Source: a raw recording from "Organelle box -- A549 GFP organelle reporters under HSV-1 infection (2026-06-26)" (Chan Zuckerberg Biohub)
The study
Live A549 human lung adenocarcinoma cells, each well carrying one GFP-tagged organelle marker, are left uninfected or given mCherry-tagged herpes simplex virus 1 (HSV-1) at MOI 3 and imaged every 3 h on a spinning-disk confocal.

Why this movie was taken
It is one of 32 infected fields (wells B1 and C1) filmed with this marker, alongside 9 uninfected fields (well A1), in a collection pairing organelle reporters with infection. This field is from infected well C1. Top left: GFP-tagged NPM1, a nucleolus marker, as a maximum projection that may not span the cells' whole depth. Top right: label-free phase reconstructed from brightfield, one plane. Bottom left: the virus's mCherry, which fills infected cells, one plane. Bottom right: Hoechst (DNA), one plane. There are 7 frames, at 0, 3, 6, 9, 12, 15 and 18 h after virus was added; 0.352 µm per pixel. Contrast is fixed, with gamma 0.7 for fluorescence, and the brightest parts can saturate. Bleaching, drift and focus are not corrected. Cells can move, divide or detach unseen between frames. Fields of one well may overlap and are not independent replicates. The field was not chosen for what it shows and may be uneventful.

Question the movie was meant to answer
Do the NPM1 signal, the DNA stain, cell shape and the viral mCherry signal change over 18 h after virus addition, and if so, when and in which cells?

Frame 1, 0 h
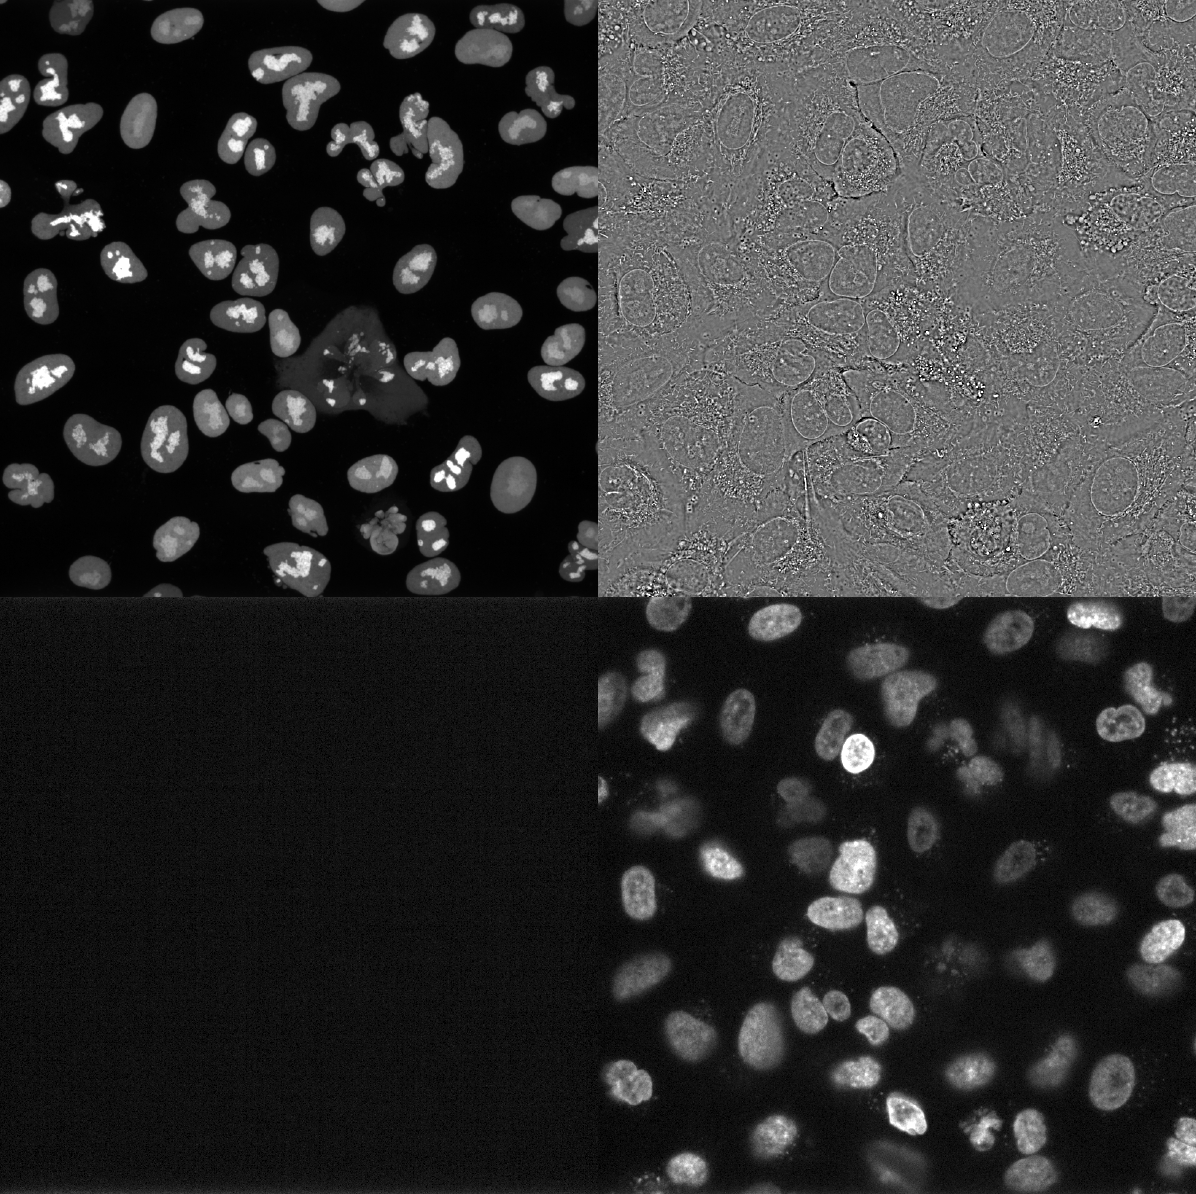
These A549 lung carcinoma cells carry GFP on NPM1, an abundant protein of the nucleolus's outer granular component, where ribosomal subunits are assembled. NPM1 condenses there with ribosomal RNA and exchanges with a dilute nucleoplasmic pool, so its distribution reports on nucleolar organisation. HSV-1 also works in the nucleus: in other studies its replication compartments expand there, push host chromatin to the margin and disturb nucleoli, and NPM1 disperses. The experiment asks whether and when that happens here, with mCherry marking cells that express viral genes.

At 0 h no cell shows mCherry above background, as expected before viral gene expression; this does not tell us which cells have taken up virus. Most nuclei hold bright, irregular NPM1 nucleoli in a dimmer nucleoplasm, though a few show weak contrast between the two, so diffuse NPM1 alone cannot be read as infection later. Hoechst fills most nuclei with textured chromatin, and the cells lie flat and spread in a nearly continuous layer.

The population is already uneven: several nuclei are lobed or fragmented, one resembles a cluster of petals, and one large cell has NPM1 throughout its cytoplasm around scattered bright pieces, probably from faulty division or a leaky nuclear envelope. These abnormalities precede any detectable viral expression.

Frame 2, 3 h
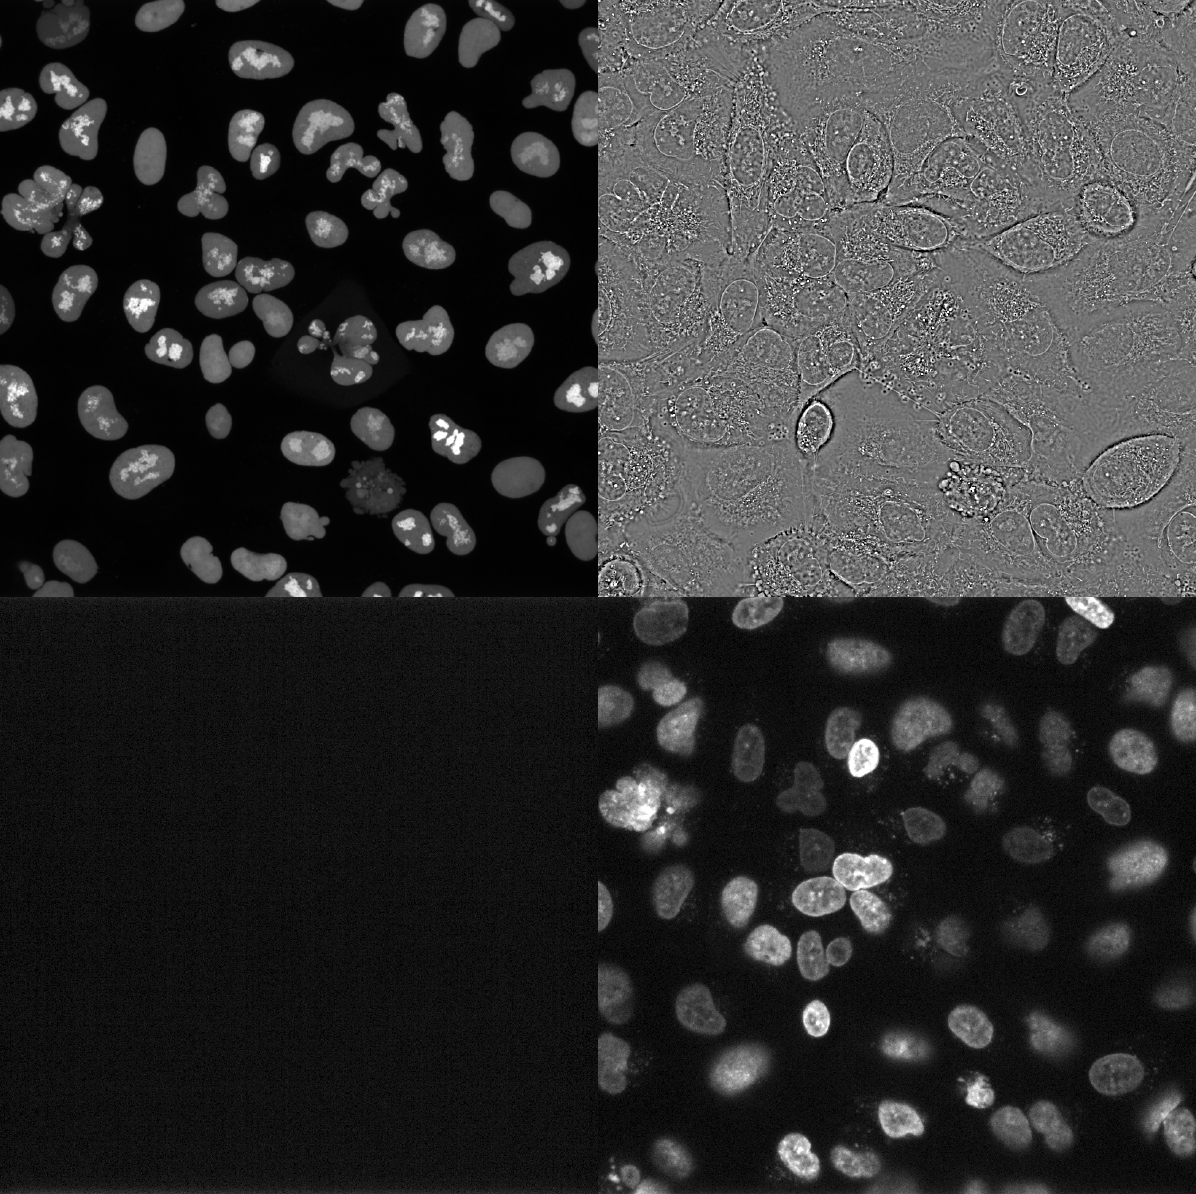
Most cells keep their nucleoli, but a minority are losing the NPM1 contrast between nucleolus and nucleoplasm. About one nucleus in eleven now looks uniform, where none did at 0 h and none does in uninfected fields at this age. They include the large oval nucleus, whose nucleolus was already faint, and a large-and-small nuclear pair left of centre. Early viral disturbance of the nucleolus would explain this, but mCherry remains at background everywhere, so no single nucleus can be assigned.

The large cell with cytoplasmic NPM1 recovers: its cytoplasm dims while several nuclear lobes refill around their nucleoli, so the envelope is closed and import is working. A recent abnormal division or a repaired rupture could both give this. In uninfected fields, flat cells just out of mitosis also carry cytoplasmic NPM1 around bright nuclear pieces, and lose it within hours.

The cell with the petal-like nucleus now has NPM1 spread through a blebbed body and compact, fragmented DNA. It may be dying, or it too may have lost its nuclear envelope. It was abnormal before viral expression, so infection need not be responsible. Several other cells have pulled in to sharp-edged spindles or ovals, possibly an early infection response, but not a specific one.

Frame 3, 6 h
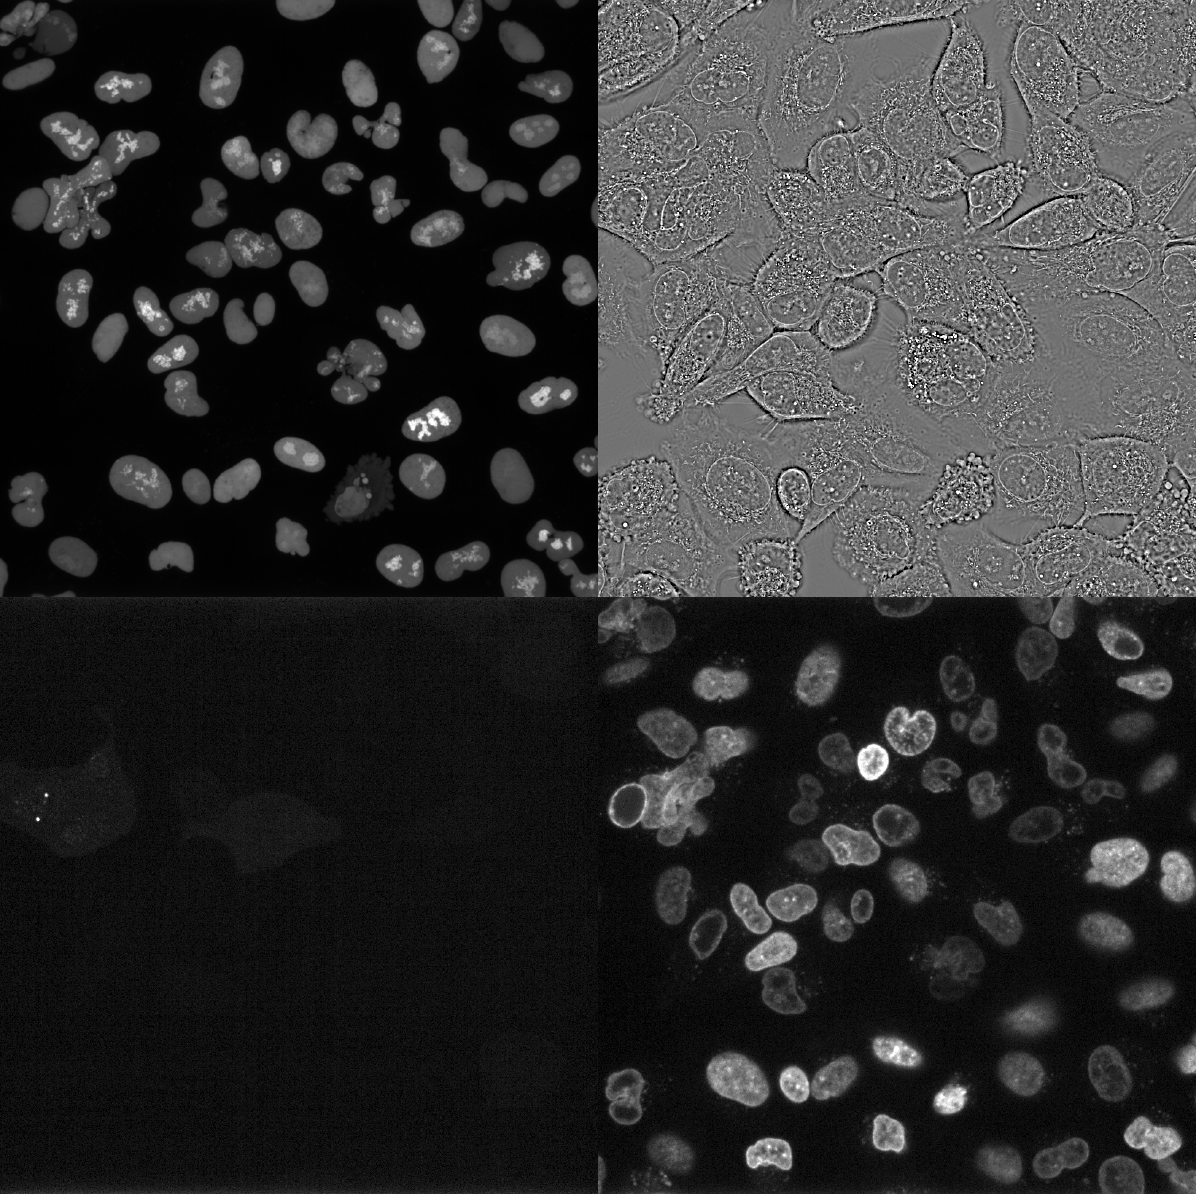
Viral gene expression is now becoming detectable, and nuclear disturbance is spreading beyond the cells that show it. mCherry rises faintly in two cells and only marginally in a few more. One is the cell holding the multilobed giant nucleus; the other lies near the centre and its nucleolus has broken into specks. The giant's first bright mCherry puncta lie inside its nuclei, most of them in an oval nucleus beside the lobes, which suggests viral protein gathering in the nucleus. Absence of mCherry elsewhere does not mean absence of infection, because a fluorescent product lags entry.

In nearly half of nuclei Hoechst is now brighter at the rim than inside, compared with fewer than a fifth in uninfected fields. The punctate oval nucleus has the clearest rim and uniform NPM1, and a notched nucleus that had a clear nucleolus at 3 h has largely lost it. Growing replication compartments probably displace chromatin outward and disturb nucleoli, though no viral DNA is labelled. Other cells keep bright nucleoli, so progress is uneven.

Many cells have contracted, opening gaps in the layer, as HSV-1 often causes. The large recovering cell has cleared NPM1 from its cytoplasm. The blebbed cell remains attached with compact DNA and a more distinct nucleus, making apoptosis less certain.

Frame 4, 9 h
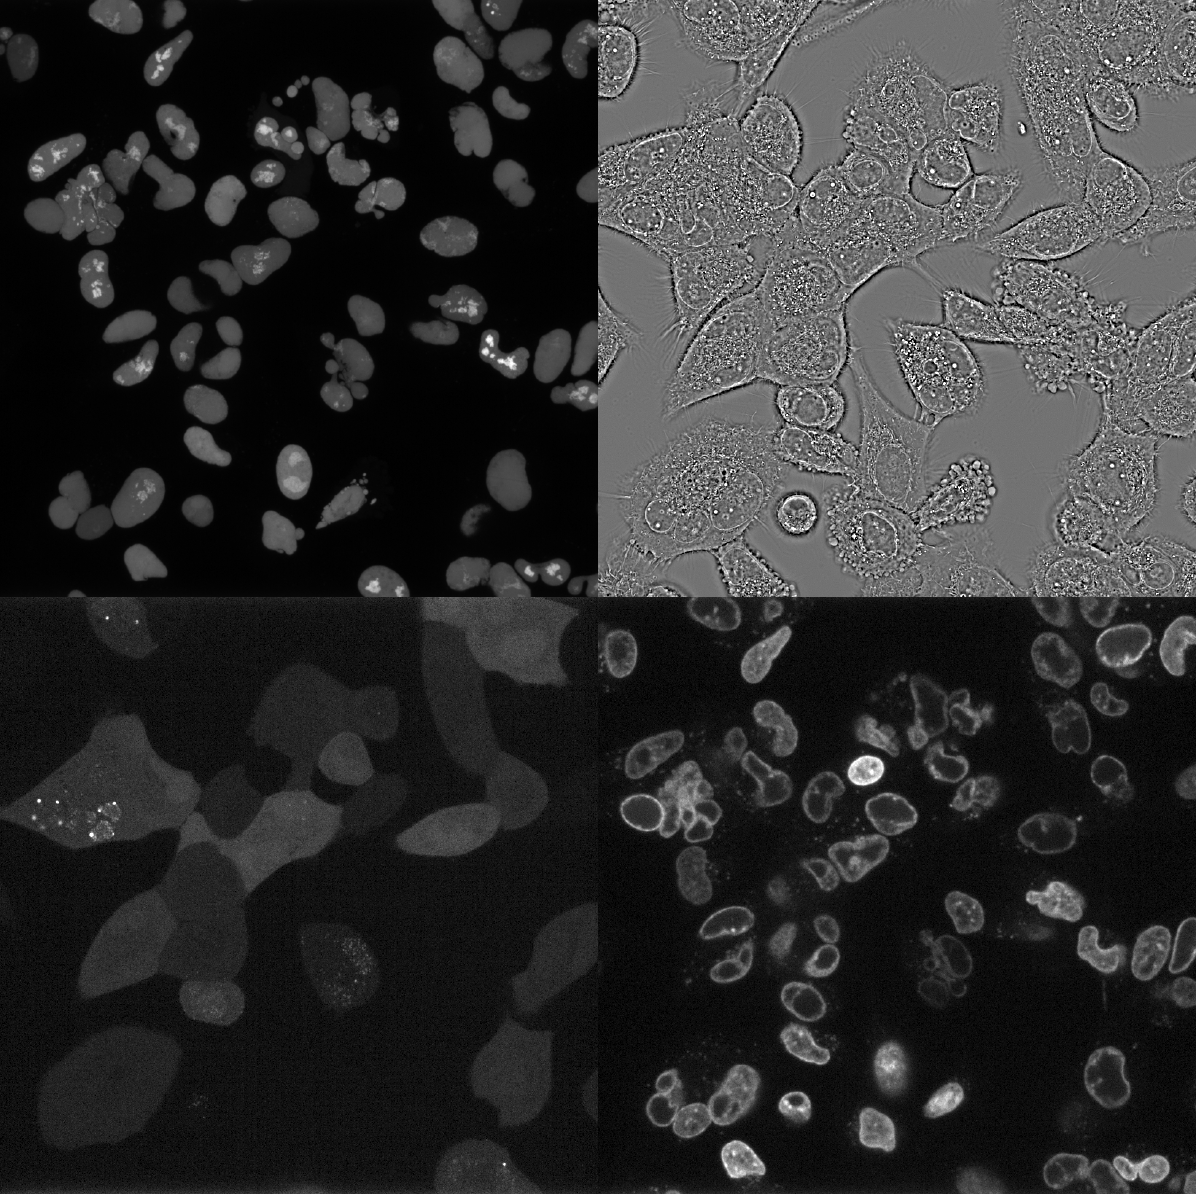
Viral expression has spread from a few cells to much of the field: mCherry now covers about a third of it at different levels, so infection is progressing asynchronously. Most nuclei have Hoechst rims around interiors that NPM1 fills evenly, so chromatin is displaced while nucleoplasmic NPM1 stays. Expanding replication compartments probably do this, though no viral DNA is labelled. Several nuclei are also bent into crescents; the dark gaps they border are granular cytoplasm outside the nucleus.

NPM1 dispersal follows mCherry only loosely. Many positive nuclei are uniform or specked, and about half of mCherry-dark nuclei keep bright nucleoli, but the giant retains specks while several mCherry-dark nuclei are uniform. The large cell that recovered its nuclear NPM1, now vacuolated, has lost most nucleolar fragments.

mCherry puncta multiply inside the giant's nuclear lobes and in those of the vacuolated cell. This favours viral protein assemblies or aggregates over lysosomes; in other work a tagged capsid protein can aggregate in nuclei [PMC3432071].

Near the top, two neighbouring cells now have faint cytoplasmic NPM1 around lobed nuclei, from a leaky envelope or faulty division. The blebbed cell does the reverse: its cytoplasm clears as NPM1 concentrates in a tapered nucleus, so it still retains nuclear protein and is not clearly dead. Cells have contracted further.

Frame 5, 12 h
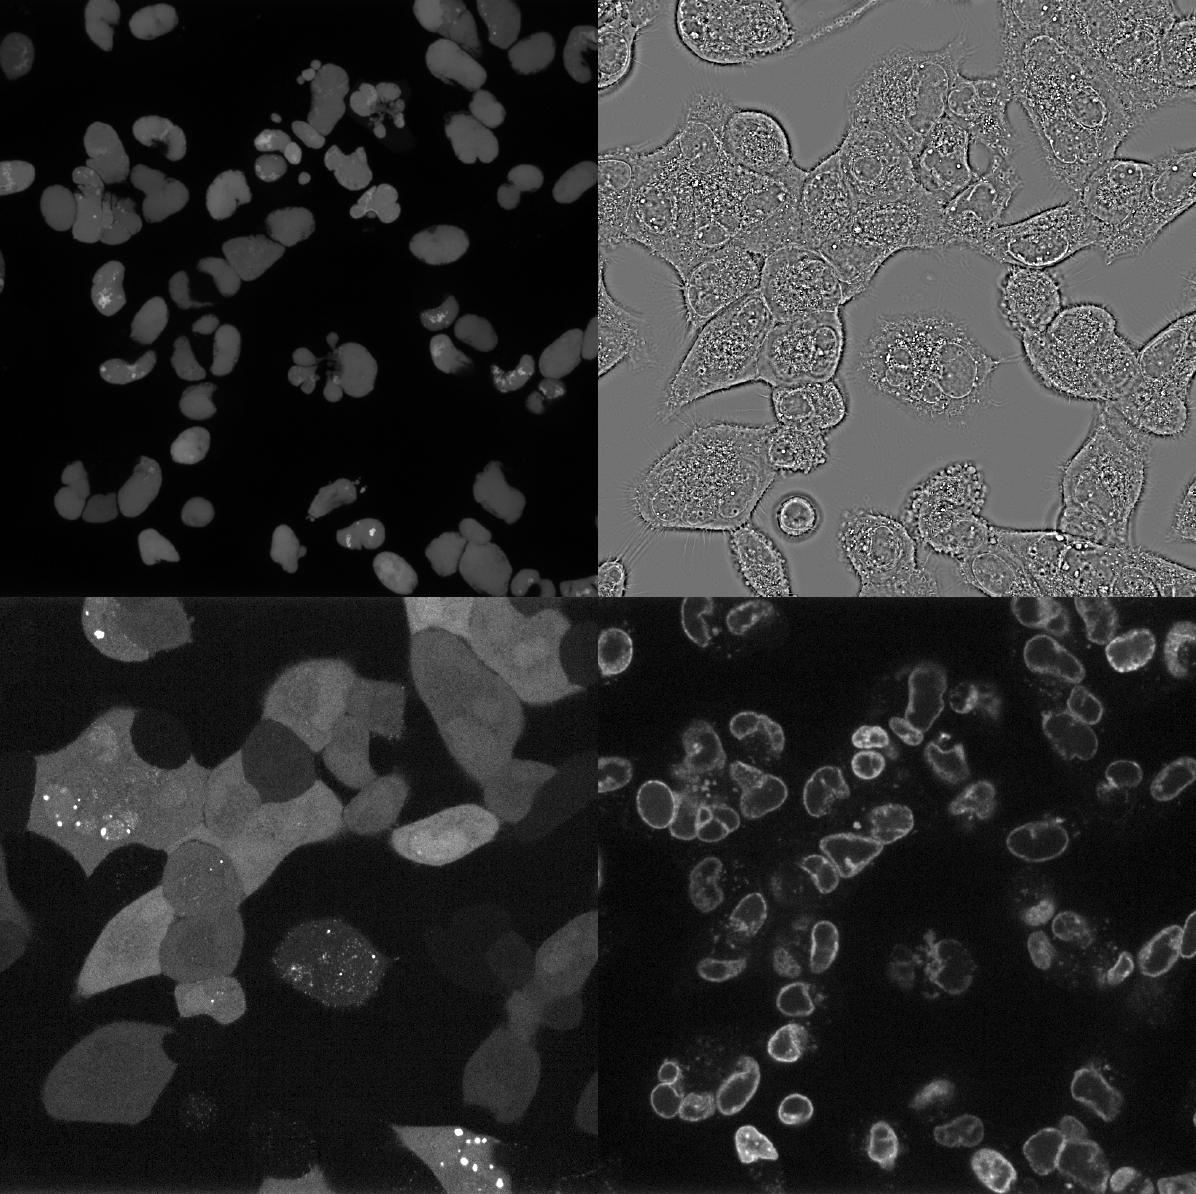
Infection has moved deeper in cells already expressing viral genes and is reaching later ones. mCherry brightens in most positive cells and appears faintly in others. One sequence is clear: a nucleus in the central cluster that had bright, filled chromatin and a dark cytoplasm at 9 h now shows a Hoechst rim, while its cell gains weak mCherry. Chromatin displacement therefore accompanies early detectable expression there, consistent with growing replication compartments. Rims now mark about nine nuclei in ten.

NPM1 dispersal has advanced: half of the nuclei look uniform and only a tenth keep strong nucleoli. The giant has lost most of its remaining specks, as has the large cell near the lower left, which also contracts and turns smoother-edged. mCherry-poor cells still hold some of the clearest nucleoli, strengthening the link, but other mCherry-poor nuclei are already uniform.

Bright puncta persist inside the giant's nuclei and grow in those of a cell at the lower edge. The vacuolated cell spreads, and its puncta, nearly all nuclear at 9 h, now lie in the cytoplasm too. Nuclear viral assemblies with some export would fit, though protein aggregates are possible.

Of the two cells with faint cytoplasmic NPM1, one has cleared it; the petal-nucleus cell near the top has not. The blebbed cell persists without detectable mCherry, its Hoechst dimmer.

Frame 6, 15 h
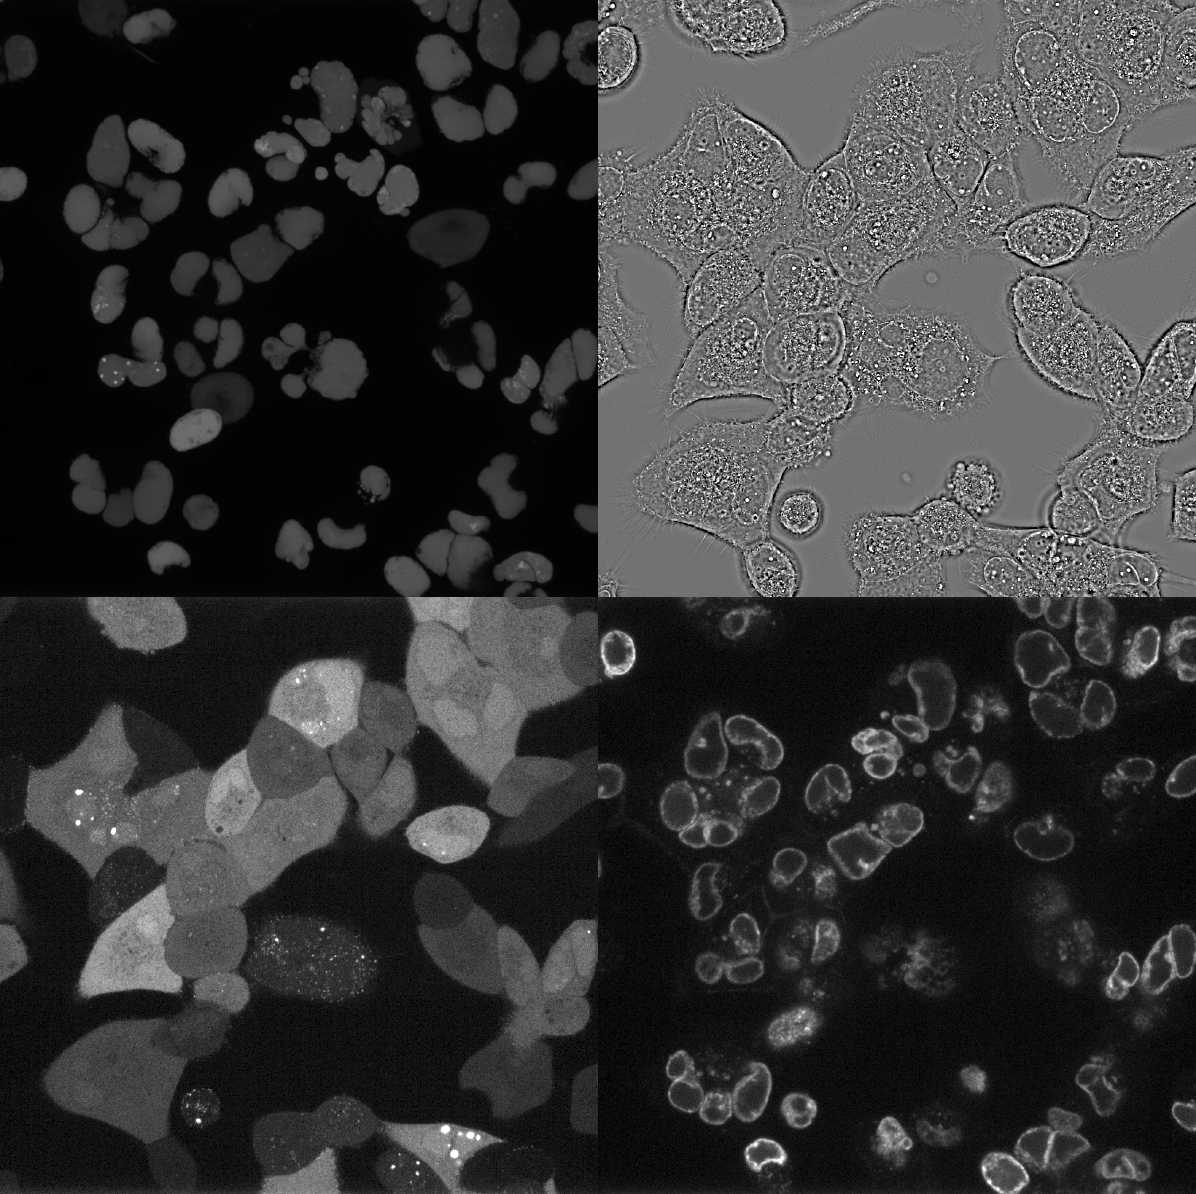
Infection continues to spread and the nuclear barrier fails more strongly in some cells. In the bright mCherry oval cell right of centre, NPM1 drops and spreads to the cell's edges while Hoechst still outlines a nucleus; in a rounded cell of the central column, NPM1 also fills the cell as its Hoechst rim fades. A third cell at the upper edge looks similar, and the petal-nucleus cell keeps its fainter leak. Without the bright condensed chromosomes that mark dividing uninfected cells, mitosis is unlikely. Nuclear-envelope rupture or severe late-infection damage would explain it, though blocked NPM1 import is possible.

Late cells are catching up. A pair to the right, near background at 12 h, now has clear mCherry, and its specked NPM1 crescents have become thin, largely speck-free slivers around granular cytoplasm. Three nuclei in four now lack nucleolar contrast, while none do in uninfected fields, which again ties nucleolar loss to infection. Hoechst is blurred in the pair and in the vacuolated cell, possibly from focus, so chromatin breakdown is unproven. The vacuolated cell stays spread.

mCherry puncta now appear outside nuclei as well as inside them in several cells. The blebbed cell has rounded into a beaded body with compact DNA and fragmented NPM1, strengthening the case for apoptosis, still without detectable mCherry.

